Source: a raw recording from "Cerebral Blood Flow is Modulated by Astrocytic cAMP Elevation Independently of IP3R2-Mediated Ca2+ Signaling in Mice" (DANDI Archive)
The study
Astrocytes wrap the brain's blood vessels. The authors ask whether a rise in astrocyte cAMP changes vessel diameter, and whether that needs calcium release through the IP3 receptor type 2 (IP3R2). bPAC, a bacterial enzyme that makes cAMP under blue light, was expressed in mouse cortical astrocytes by AAV.

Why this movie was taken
It is one of many recordings made to compare wild-type and IP3R2 knockout mice; it was not chosen for what it shows and may be uneventful. Awake female IP3R2 knockout with bPAC, about 15 weeks; somatosensory cortex from above, one-photon macroscope. Left: fluorescence of Pink Flamindo in astrocytes, brighter as cAMP rises; vessels are dark, single cells not resolved. Right: smoothed change from the first 18 s (mid-grey none, white brighter, black dimmer; ±13.4%). Blue light at 18.9-19.9 s; the even flash then is light leaking into the camera. Clip 0-119.2 s, an excerpt of a longer recording, 0.8 s per frame, each averaging 4 raw frames. Blood volume, movement and bleaching also change brightness; motion and bleaching are uncorrected. Scale not recorded; the picture may be rotated or mirrored.

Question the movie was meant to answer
Does brightness over the cortex or along the vessels change after the blue-light pulse in a mouse lacking IP3R2, and if so when, where and in which direction?

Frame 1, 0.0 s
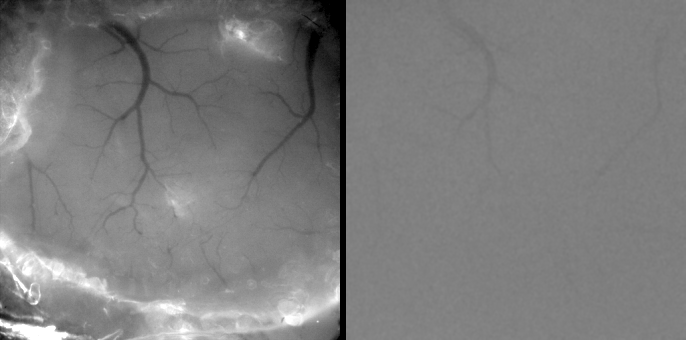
Astrocytes tile this cortex and press their endfeet against its vessels, so they sit between neurons and blood supply. Their cAMP normally rises when transmitters such as noradrenaline act on Gs-coupled receptors. Here bPAC will bypass those receptors and make cAMP directly from ATP under blue light. Pink Flamindo should report the rise as a brightness gain pooled over many astrocytes. IP3R2 is the main channel releasing calcium from astrocyte endoplasmic reticulum, so its loss tests whether cAMP can still influence vessels without that release.

Blood supply shows as branching surface vessels, dark because haemoglobin absorbs light and the blood carries no sensor. The broad, tapering trunks are probably veins, but flow direction and oxygenation are not visible. A vessel that widens or fills would darken its course and margins, and one that narrows would brighten them, even with cAMP unchanged.

The cortex is now at rest before the pulse. Astrocyte signal across the parenchyma lies close to its 18 s mean, with no local hotspot. The two main trunks and their branches are slightly darker than that mean, suggesting a little more blood at this moment, as spontaneous vasomotion or a change in arousal in an awake mouse could produce. Slight tissue movement is an alternative.

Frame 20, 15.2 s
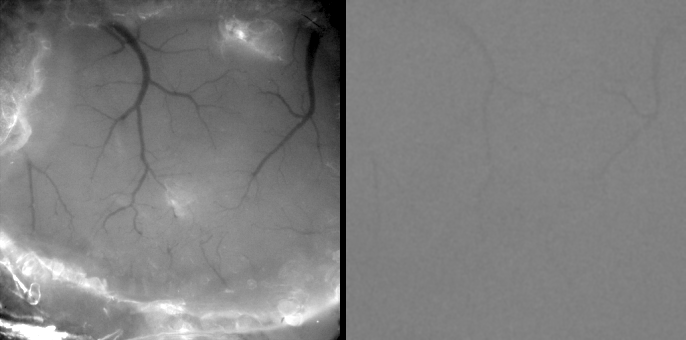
The cortex is still at rest before the pulse, and its blood supply fluctuates around baseline with no lasting trend. The vessel trees start slightly dark, turn faintly bright by 4.8 s and are slightly dark again at 8.0 s. From 9.6 to 11.2 s both trees brighten, the light lost over their trunks falling by up to about 10%, and by 10.4 s the parenchyma brightens too, most strongly near the mouths of the two trunks. This has mostly faded by 12.8 s, and at 15.2 s the trunks and some side branches are faintly dark again.

Both trees change together, which argues for a shared cause rather than separate signals from local endfeet. The tissue also shifts sideways by about a tenth of a picture element at 8.8-9.6 s, so a small movement of the awake mouse, with a brief fall in blood volume or a richer oxygen supply in the veins, fits well. A sideways shift alone would not lighten whole trunks, but a focus change or a little stray light could add.

Astrocyte cAMP shows no sustained or local rise. A response to bPAC should therefore outlast these swings of a few seconds.

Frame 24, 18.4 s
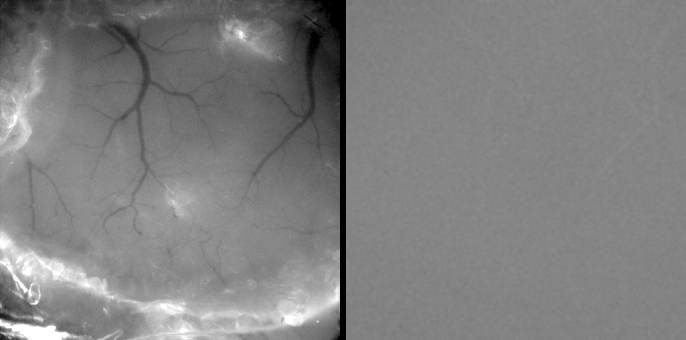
The cortex reaches the blue-light pulse still at rest, with no even flash yet. The vessel trees stay slightly dark to 16.8 s, fainter at 16.0 s, then match their baseline by 17.6 s. At 18.4 s the right-hand trunk and its long lower branch are, if anything, faintly brighter than baseline. A small passing fall in blood volume could do this, as could slight tissue movement, and the change is no larger than the earlier swings.

The parenchyma dims very slightly and evenly at 16.8-17.6 s and has recovered by 18.4 s. A shift this uniform and brief is more likely a fluctuation in illumination or shared blood volume than a fall in cAMP across all astrocytes.

Pink Flamindo therefore gives no sign of astrocyte cAMP rising on its own before bPAC is activated. The vessels also start close to baseline, so a later lasting change would not simply continue a trend already under way.

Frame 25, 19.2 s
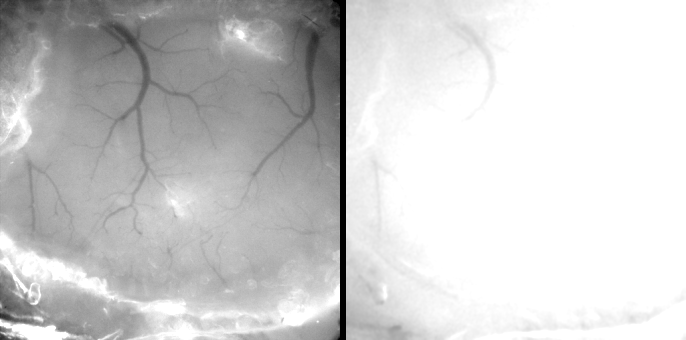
Astrocyte bPAC is now being activated: its flavin-containing BLUF domain absorbs blue light and switches on the attached cyclase, probably within this frame. In other preparations bPAC stays active for some seconds after light ends, so cAMP should keep building beyond the pulse. Pink Flamindo cannot show this yet, because the sudden gain here is leaked pulse light and saturates most of the change map.

The leak is weaker toward the left edge and over the left trunk and its upper branches. Haemoglobin absorbs blue light strongly, so blood probably removes part of the returning light; this is not evidence of dilation. The left-edge deficit may mean astrocytes there receive a lower dose, though background brightness also affects percentage change. Since this leak favours parenchyma over vessels, stray light of this kind is a less likely cause of the vessel-weighted brightening at 10.4 s.

The trunks and branches keep their course and apparent width, so no vascular response is visible yet.

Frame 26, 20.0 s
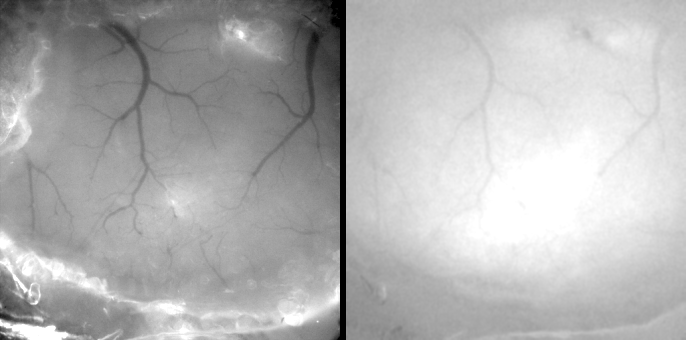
Astrocytes at the lower centre of the window may now be accumulating cAMP as bPAC drives synthesis, but this frame cannot yet separate that from the pulse. Most of the gain has collapsed as the blue light ends, while the parenchyma stays above baseline, most strongly between the lower branches of the two trunks and fading outward in all directions.

The end of the pulse may still fall within this average, so leaked light shaped like the beam could give this pattern. A patch with more bPAC and sensor, or a higher dose, would look similar. Blue light can also briefly brighten some mApple-based sensors without any cAMP change, and Pink Flamindo is built on mApple. Persistence or growth in later frames would favour cAMP.

The vessels gain less than the surrounding parenchyma, as expected where blood carries no sensor and absorbs light. Their courses and apparent widths are unchanged, so there is still no sign of dilation or constriction.

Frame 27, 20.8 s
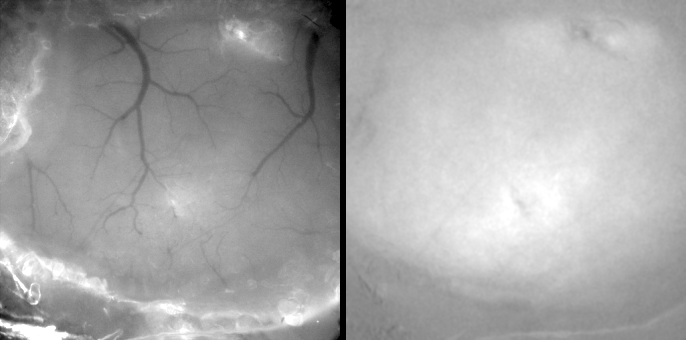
Astrocytes across the exposed cortex probably now hold raised cAMP. Pink Flamindo stays above baseline about 0.9 s after the blue light ended, by about 12% at the lower centre but only about 2% over bright tissue beyond the lower margin, so leaked light no longer explains the gain. The gain is strongest around the bright spot beside the left tree's lower branches, which may be a virus injection site with more bPAC and sensor, though a higher light dose there would look similar.

The signal has fallen since 20.0 s, and the dark vessel trees have almost vanished from the change map. Light over vessels comes largely from surrounding tissue, so a proportional sensor gain would raise both alike. The vessel deficit at 20.0 s was therefore mainly leaked light, not a lack of sensor in blood, as I suggested.

Blue light alone can brighten mApple-based calcium sensors briefly [PMC4846379], but it raised Pink Flamindo little in cultured cells without bPAC [PMC5544736], so cAMP is the likelier cause. The two trees show neither dilation nor constriction. Two thin diagonal lines in the lower cortex, where the raw image has no matching dark vessel, now look slightly dark. They may be arterioles, whose oxygenated blood absorbs little red light, starting to fill; a weaker sensor gain over them would look the same.

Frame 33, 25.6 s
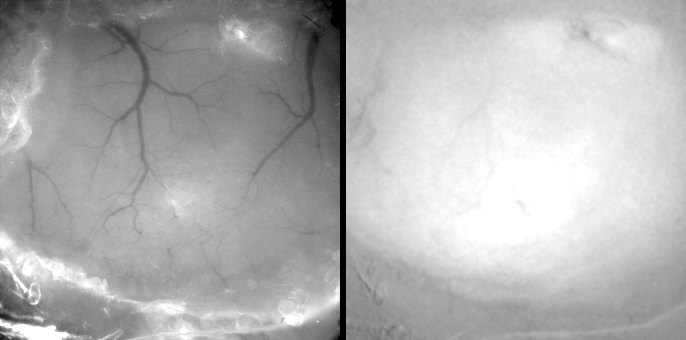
Astrocytes have probably held a nearly steady raised cAMP since 20.8 s, rather than clearly adding to it nearly 6 s after the pulse. Pink Flamindo looks broader and stronger than at 20.8 s, and its lower-centre core passes the top of the map's range at about +14%. The path was uneven: the signal strengthened at 21.6 s, sagged by 23.2 s, then climbed to its highest at 25.6 s. Bright tissue beyond the lower margin swung with it at about half the size, as in the shared swings before the pulse, although its light-evoked gain is only about a sixth of the core's. The late climb of about 2 percentage points therefore looks like a passing change in blood volume or illumination rather than new cAMP.

With that shared part set aside, the core is almost level. bPAC that stays active for a while after light, balanced by phosphodiesterase breakdown, could hold such a plateau, whereas quickly decaying blue-light brightening of the sensor would not.

Thin, slightly dark lines follow the left tree at 22.4 s, almost vanish by 24.0 s and return faintly now. Slight dilation or filling could cause this, but the swings are still within the pre-pulse range. The two fine diagonal lines in the lower cortex stay faintly dark.

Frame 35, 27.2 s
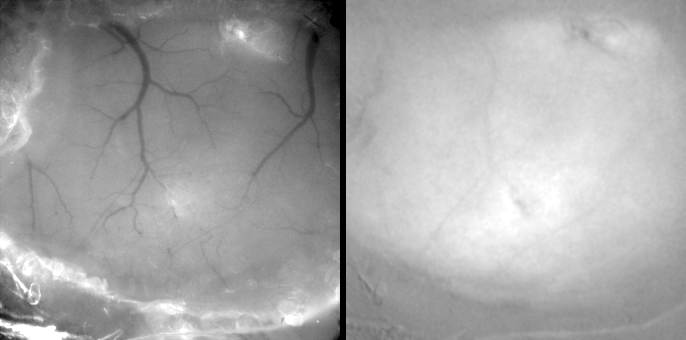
Astrocyte cAMP probably stays raised here, while a passing change in blood volume pulls the Pink Flamindo signal down. The parenchyma dims broadly from 25.6 through 27.2 s, back to its level of 20.8 s and still well above baseline, and the saturated lower-centre core shrinks to a small patch. Phosphodiesterases could be overtaking bPAC, yet a drop this large within 1.6 s is abrupt for cAMP pooled over so many astrocytes, and tissue beyond the lower margin dims as well.

The left tree supports a blood contribution: its trunk and branches darken more clearly at 26.4 s, then fade at 27.2 s while the parenchyma keeps dimming. Surface vessels filling briefly before the smaller vessels below would give this order, though tissue movement could also do so. The two fine diagonal lines in the lower cortex are most distinct as the left tree fades, as separately timed arterioles might be. In the raw image the vessels keep their apparent width, so no lasting dilation is shown.

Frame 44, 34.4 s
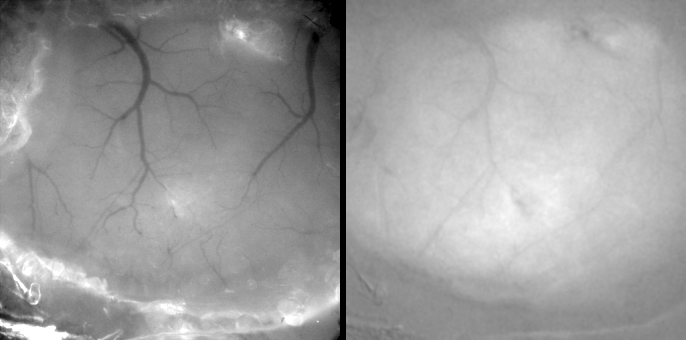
The cortical vessels now probably hold more blood, or less oxygenated blood, while astrocyte cAMP seems to remain raised. From 29.6 s the left tree darkens relative to the parenchyma and stays visible, most clearly at 32.0-33.6 s, when the light lost over it is about 10-18% greater than before the pulse; the right tree joins it more faintly. The peak exceeds every swing seen before the pulse, and the darkening spans the whole trunk for about 5 s, so movement is less likely than filling or slight dilation. Average vessel width is only about 1-4% greater, at the limit of what can be resolved, so dilation is not shown.

If blood is filling, cAMP may be acting on vessels without IP3R2, but arousal or a direct effect of blue light could do the same. Deoxygenated blood also absorbs more red light, so higher oxygen use could darken veins. At 34.4 s, as the trees begin to fade, the two fine diagonal lines in the lower cortex are again distinct, possibly arterioles filling out of step with the veins.

The parenchyma holds its level from 28.8 to 32.0 s, then dims through 34.4 s just as the trees are darkest, yet stays well above baseline, strongest at the lower centre. Added blood in small vessels probably contributes, with phosphodiesterases perhaps overtaking bPAC; one brightness channel cannot separate these.

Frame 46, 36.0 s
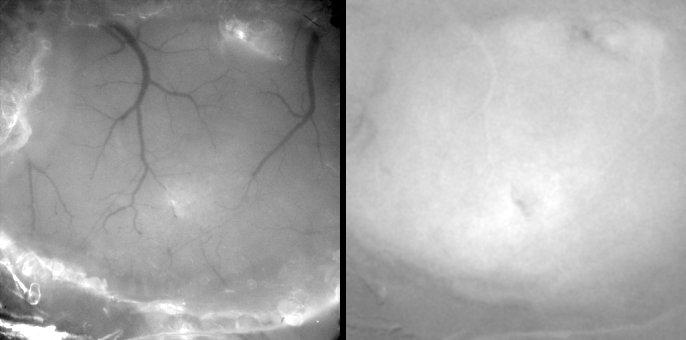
The cortical vessels probably lose their extra darkness quickly here, swinging from fuller to about their pre-pulse state, with the right trunk passing it. Both trees, dark against the parenchyma at 34.4 s, almost vanish at 35.2 s, and by 36.0 s their trunks carry bright lines. The light lost over the left tree is then within its pre-pulse scatter, while the right trunk loses nearly 10% less than before the pulse. Both trees reverse together within 1.6 s, and the tissue jumps sideways by about a fifth of a picture element at the same moment, so a movement or arousal of the mouse fits better than a slow signal from astrocyte endfeet. Less blood, better oxygenated venous blood after a brief arteriolar filling, or a focus shift could each lighten the trunks. Constriction is not shown, since vessel widths look unchanged.

The parenchyma changes little at 35.2 s and then brightens broadly at 36.0 s. Astrocyte cAMP probably remains raised, but this rebound more likely reflects less blood absorbing light than renewed synthesis, so part of the earlier dimming was probably blood too.

The filling at 34.4 s has been interrupted, which weakens a simple link to cAMP.

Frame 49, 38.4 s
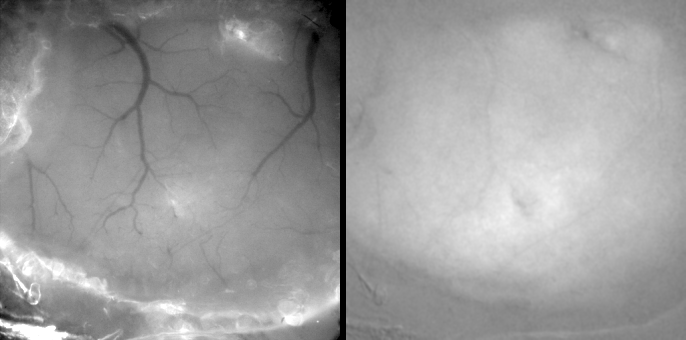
The cortical vessels stay close to their pre-pulse level here, after the brief brightening at 36.0 s. The left tree's brightness is almost gone by 36.8 s. Its lower branches turn faintly dark at 37.6 s, and by 38.4 s a thin dark line runs along the trunk too. At 38.4 s, however, the upper trunk pairs this dark line with a bright one, the pattern a small sideways tissue shift makes, so I would not call it dilation. The right trunk stays faintly bright-edged, so the two trees no longer match well.

The parenchyma holds through 36.8 s, then dims to 38.4 s, most obviously around the left tree, while the lower-centre core shrinks but stays brightest. Returning blood in small vessels could absorb this light, and phosphodiesterases clearing cAMP may add to it. Pink Flamindo remains well above baseline about 18 s after the pulse, so astrocyte cAMP is probably still raised. No lasting response is evident in the two trees at this point.

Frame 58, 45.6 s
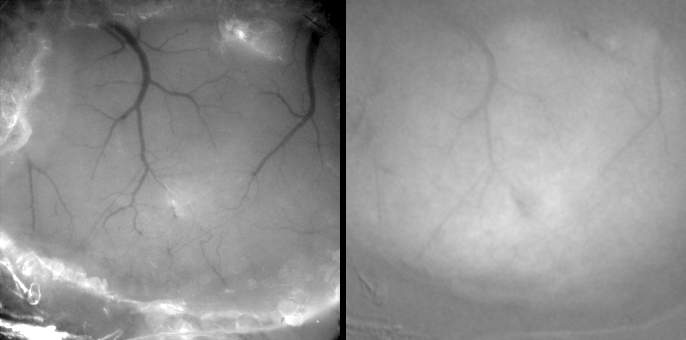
Both vessel trees probably fill with blood again here and stay fuller, while astrocyte cAMP seems to remain raised but declining. The left tree darkens against the parenchyma at 40.0 s and more sharply at 40.8 s, when the right tree joins it. Both weaken at 41.6 s, then strengthen through 44.8-45.6 s. The left tree stays darker than its pre-pulse average throughout, losing about 5-17% more light. The darkening covers whole trunks and branches, so filling, slight dilation or less oxygenated blood fits better than sideways movement alone. Average width is only about 1-4% above the pre-pulse value, too little to establish dilation.

The parenchyma brightens briefly at 39.2-40.0 s, then dims, most clearly around the left trunk, leaving the lower centre brightest. As at 32.8-34.4 s, dimming accompanies darker vessels, so absorbing blood probably contributes alongside phosphodiesterase breakdown of cAMP. The return of the darkening revives a possible IP3R2-independent vascular effect. Vasomotion or repeated arousal can explain its waxing and waning, but less easily why the average stays above the pre-pulse level.

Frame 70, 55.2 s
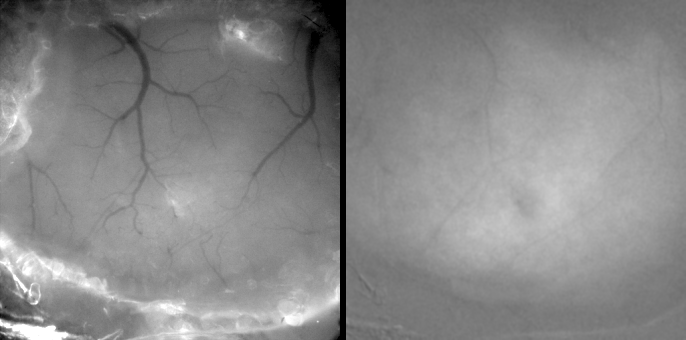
Astrocyte cAMP is probably falling now as phosphodiesterases outpace bPAC, though Pink Flamindo remains above baseline about 35 s after the pulse. The parenchyma brightens slightly to 48.0 s, dims through 52.0 s, barely rebounds at 53.6 s and is lowest at 55.2 s. Gain recedes most around the upper left tree and persists at the lower centre. Cortex near the upper margin is already almost 2% below its pre-pulse level while tissue beyond the lower margin is not, so added blood there probably contributes.

The bright spot at the lower centre responded almost as strongly as its surroundings at first, but now keeps only about 60% of their gain. Fixed background fluorescence would dilute its response by a constant share, so an earlier local fall in cAMP fits better.

The left tree almost vanishes at 47.2 s, darkens at 48.8 s and most sharply at 52.0 s, then fades by 55.2 s. It waxes and wanes, yet on average stays about 5-7% darker than before the pulse until 54.4 s, so the fuller state persists in pulses. At 55.2 s two thin diagonal dark lines stand out again in the lower cortex while the trunks are faint, as at 34.4 s. They match no dark vein in the raw image and are probably arterioles changing out of step with the trees.

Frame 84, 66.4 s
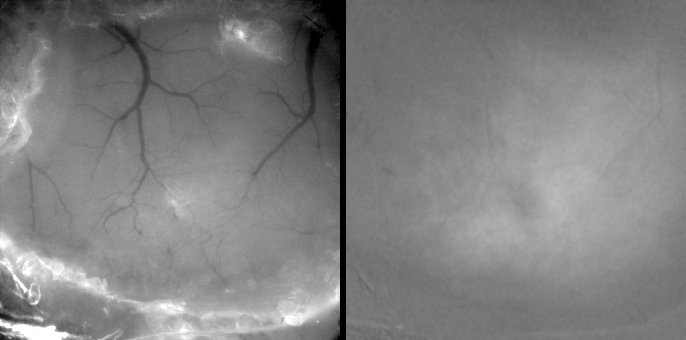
Astrocyte cAMP is probably returning toward baseline, as phosphodiesterases clear what bPAC made. Pink Flamindo brightens marginally at 56.0-56.8 s, then declines gradually to its lowest level here at 66.4 s, about 46 s after the pulse. The decline is uneven: cortex around and left of the left tree now nearly matches the tissue beyond the lower margin, while gain persists at the lower centre and between the two trees. The left edge also received less leaked blue light at 19.2 s, so a smaller dose there may explain its earlier recovery. Bleaching or extra blood in small vessels could add to the dimming; cortex near the upper margin is about 2% dimmer than tissue beyond the lower one.

The main vascular change is that the trees return to their pre-pulse darkness. The left tree darkens at 57.6 s, fades by 59.2-60.8 s, darkens weakly at 62.4 s and vanishes again at 64.8 s, when the right tree turns bright. Both show thin dark lines at 66.4 s. These swings now centre on the pre-pulse level, so the extra blood or lower oxygenation of the preceding half minute has largely ended. The diagonal lines of 55.2 s weaken and are faint by 60.8 s.

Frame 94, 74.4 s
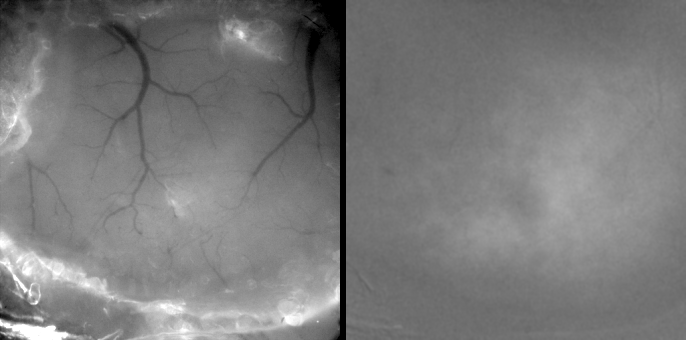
Astrocyte cAMP is probably still declining toward baseline, with fluctuating blood volume superimposed. Pink Flamindo rebounds at 68.0-68.8 s, then fades unevenly to its lowest level so far at 74.4 s, about 54 s after the pulse. At 68.0 s both vessel trees brighten together with the parenchyma, so a brief loss of blood is a likelier cause than renewed cAMP synthesis, though a focus shift could also do this. Some of the low signal at 66.4 s was therefore probably blood rather than cleared cAMP.

The left tree turns thinly dark by 69.6-70.4 s, both trees are faintly bright at 72.8 s, and almost nothing of them remains at 74.4 s. With the vessels back near their surroundings, added blood in the large trunks does not obviously explain the final dimming; phosphodiesterase activity or sensor bleaching fits better. The residual gain lies between the trees and at the lower centre, around the bright spot, which has lost nearly all its gain. Measured against tissue beyond the lower margin, the lower centre still keeps about two fifths of its early excess, so clearance there is far from complete. Vessel widths look unchanged, and the trees now fluctuate around their pre-pulse level.

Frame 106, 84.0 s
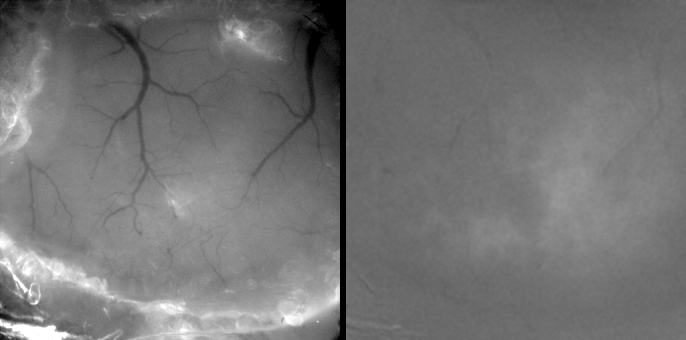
Astrocyte cAMP is probably still falling slowly, about 64 s after the pulse, with faster blood-volume swings or small movements superimposed. Pink Flamindo rebounds broadly at 76.0 s as both vessel trees turn bright, then declines to its lowest level so far at 84.0 s. The trees are bright again at 82.4 s, yet the parenchyma is clearly dimmer than at 76.0 s. Blood filling the large vessels therefore does not readily explain the loss, so phosphodiesterase clearance or sensor bleaching fits better.

The left trunk reverses to dark at 79.2 s, and thin dark lines mark parts of both trees at 84.0 s. The right tree's lower branch shows paired bright and dark edges, so movement contributes. No lasting dilation or constriction is evident.

Remaining gain lies between the trees and at the lower centre. Around the left tree, cortex is now no brighter than tissue beyond the lower margin, consistent with earlier recovery there.

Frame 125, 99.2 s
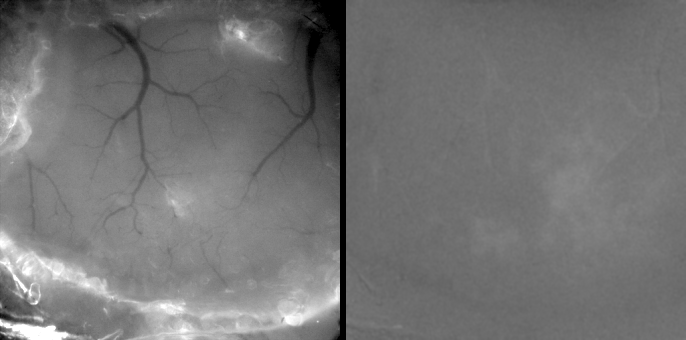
Astrocyte cAMP is probably approaching its resting level about 79 s after the pulse, with the last excess in the area that responded most strongly. Pink Flamindo rebounds briefly at 86.4-87.2 s as both vessel trees turn bright, which again suggests a passing loss of blood or a focus shift. A stronger vascular swing follows at 92.8 s, when both trees brighten along their whole courses, losing about 6-10% less light than before the pulse, and fade by 94.4 s. The sensor signal otherwise declines gradually through 96.8 s and barely changes by 99.2 s. The remaining gain shrinks to a weak patch between the trees and a fainter one at the lower centre. A slow decline that keeps this pattern fits phosphodiesterase clearance from a higher peak; uniform bleaching alone would not flatten it.

Cortex near the upper margin stays slightly darker than its surroundings, as it has been since about 50 s. Bleaching or more blood in small vessels could lower it, so the signal may understate any cAMP still left.

Part of the left trunk is dark at 94.4 s and bright at 96.8 s, and the right tree is mainly faintly bright at 99.2 s. Vessel widths look unchanged, so these reversals give no evidence of sustained dilation or constriction.

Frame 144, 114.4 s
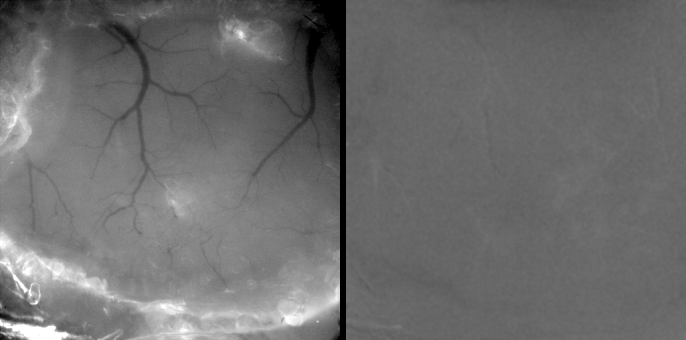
Astrocyte cAMP has probably come close to rest by 114.4 s, about 95 s after the pulse. The Pink Flamindo excess between the trees holds at 101.6 s, weakens by 104.0 s and is now barely visible, while the lower-centre patch has almost merged with its surroundings. This fading contrast fits phosphodiesterases finishing clearance where the rise was largest.

The whole map sits about 2-3% below its pre-pulse level, even beyond the lower margin, where there was little response and the level has changed little since 99.2 s. No such decline preceded the pulse, and this one has nearly stopped, so steady bleaching fits poorly. Lamp drift, a lasting effect of blue light on the sensor or a small undershoot of cAMP cannot be told apart. Absolute brightness was therefore already an unreliable guide to resting cAMP by 99.2 s.

The left tree turns bright along its length at 107.2 s, the right tree's lower branch is clearest at 109.6-110.4 s, and both fade from 112.0 s. Slightly less blood or a focus shift could do this. Only thin, partly paired lines remain and vessel widths look unchanged to the eye, so no lasting dilation or constriction is evident.

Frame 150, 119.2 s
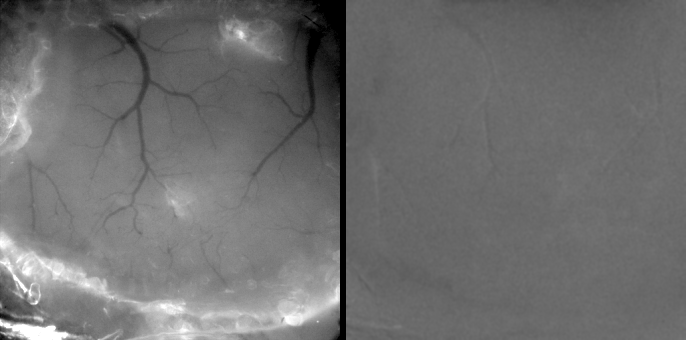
Astrocyte cAMP probably stays near rest while the vessels go through one more passing swing, about 99 s after the pulse. Both trees brighten from 115.2 s, peak at 116.8 s down to the left tree's fine lower branches, and largely fade by 118.4 s. Whole courses brighten without dark partner edges, so a brief loss of blood fits better than sideways movement, though a focus shift remains possible. By 119.2 s the left trunk shows only thin, partly paired lines, and vessel widths look unchanged.

The parenchyma lifts slightly around 116.8-117.6 s and sinks back, as less absorbing blood would allow. Only a trace of Pink Flamindo excess remains between the trees.

Without IP3R2, astrocytes thus still probably raised cAMP for about a minute or more. The vessels show short swings throughout, also before the pulse. Between about 29 and 58 s, however, the left tree was on average darker than before it, and the right tree more weakly, with a brief return to the pre-pulse level at 36.0 s. Slight dilation, more blood or less oxygenated blood could cause this. Proof of a cAMP effect would need blood-volume measurements, a light-only control and wild-type comparison.

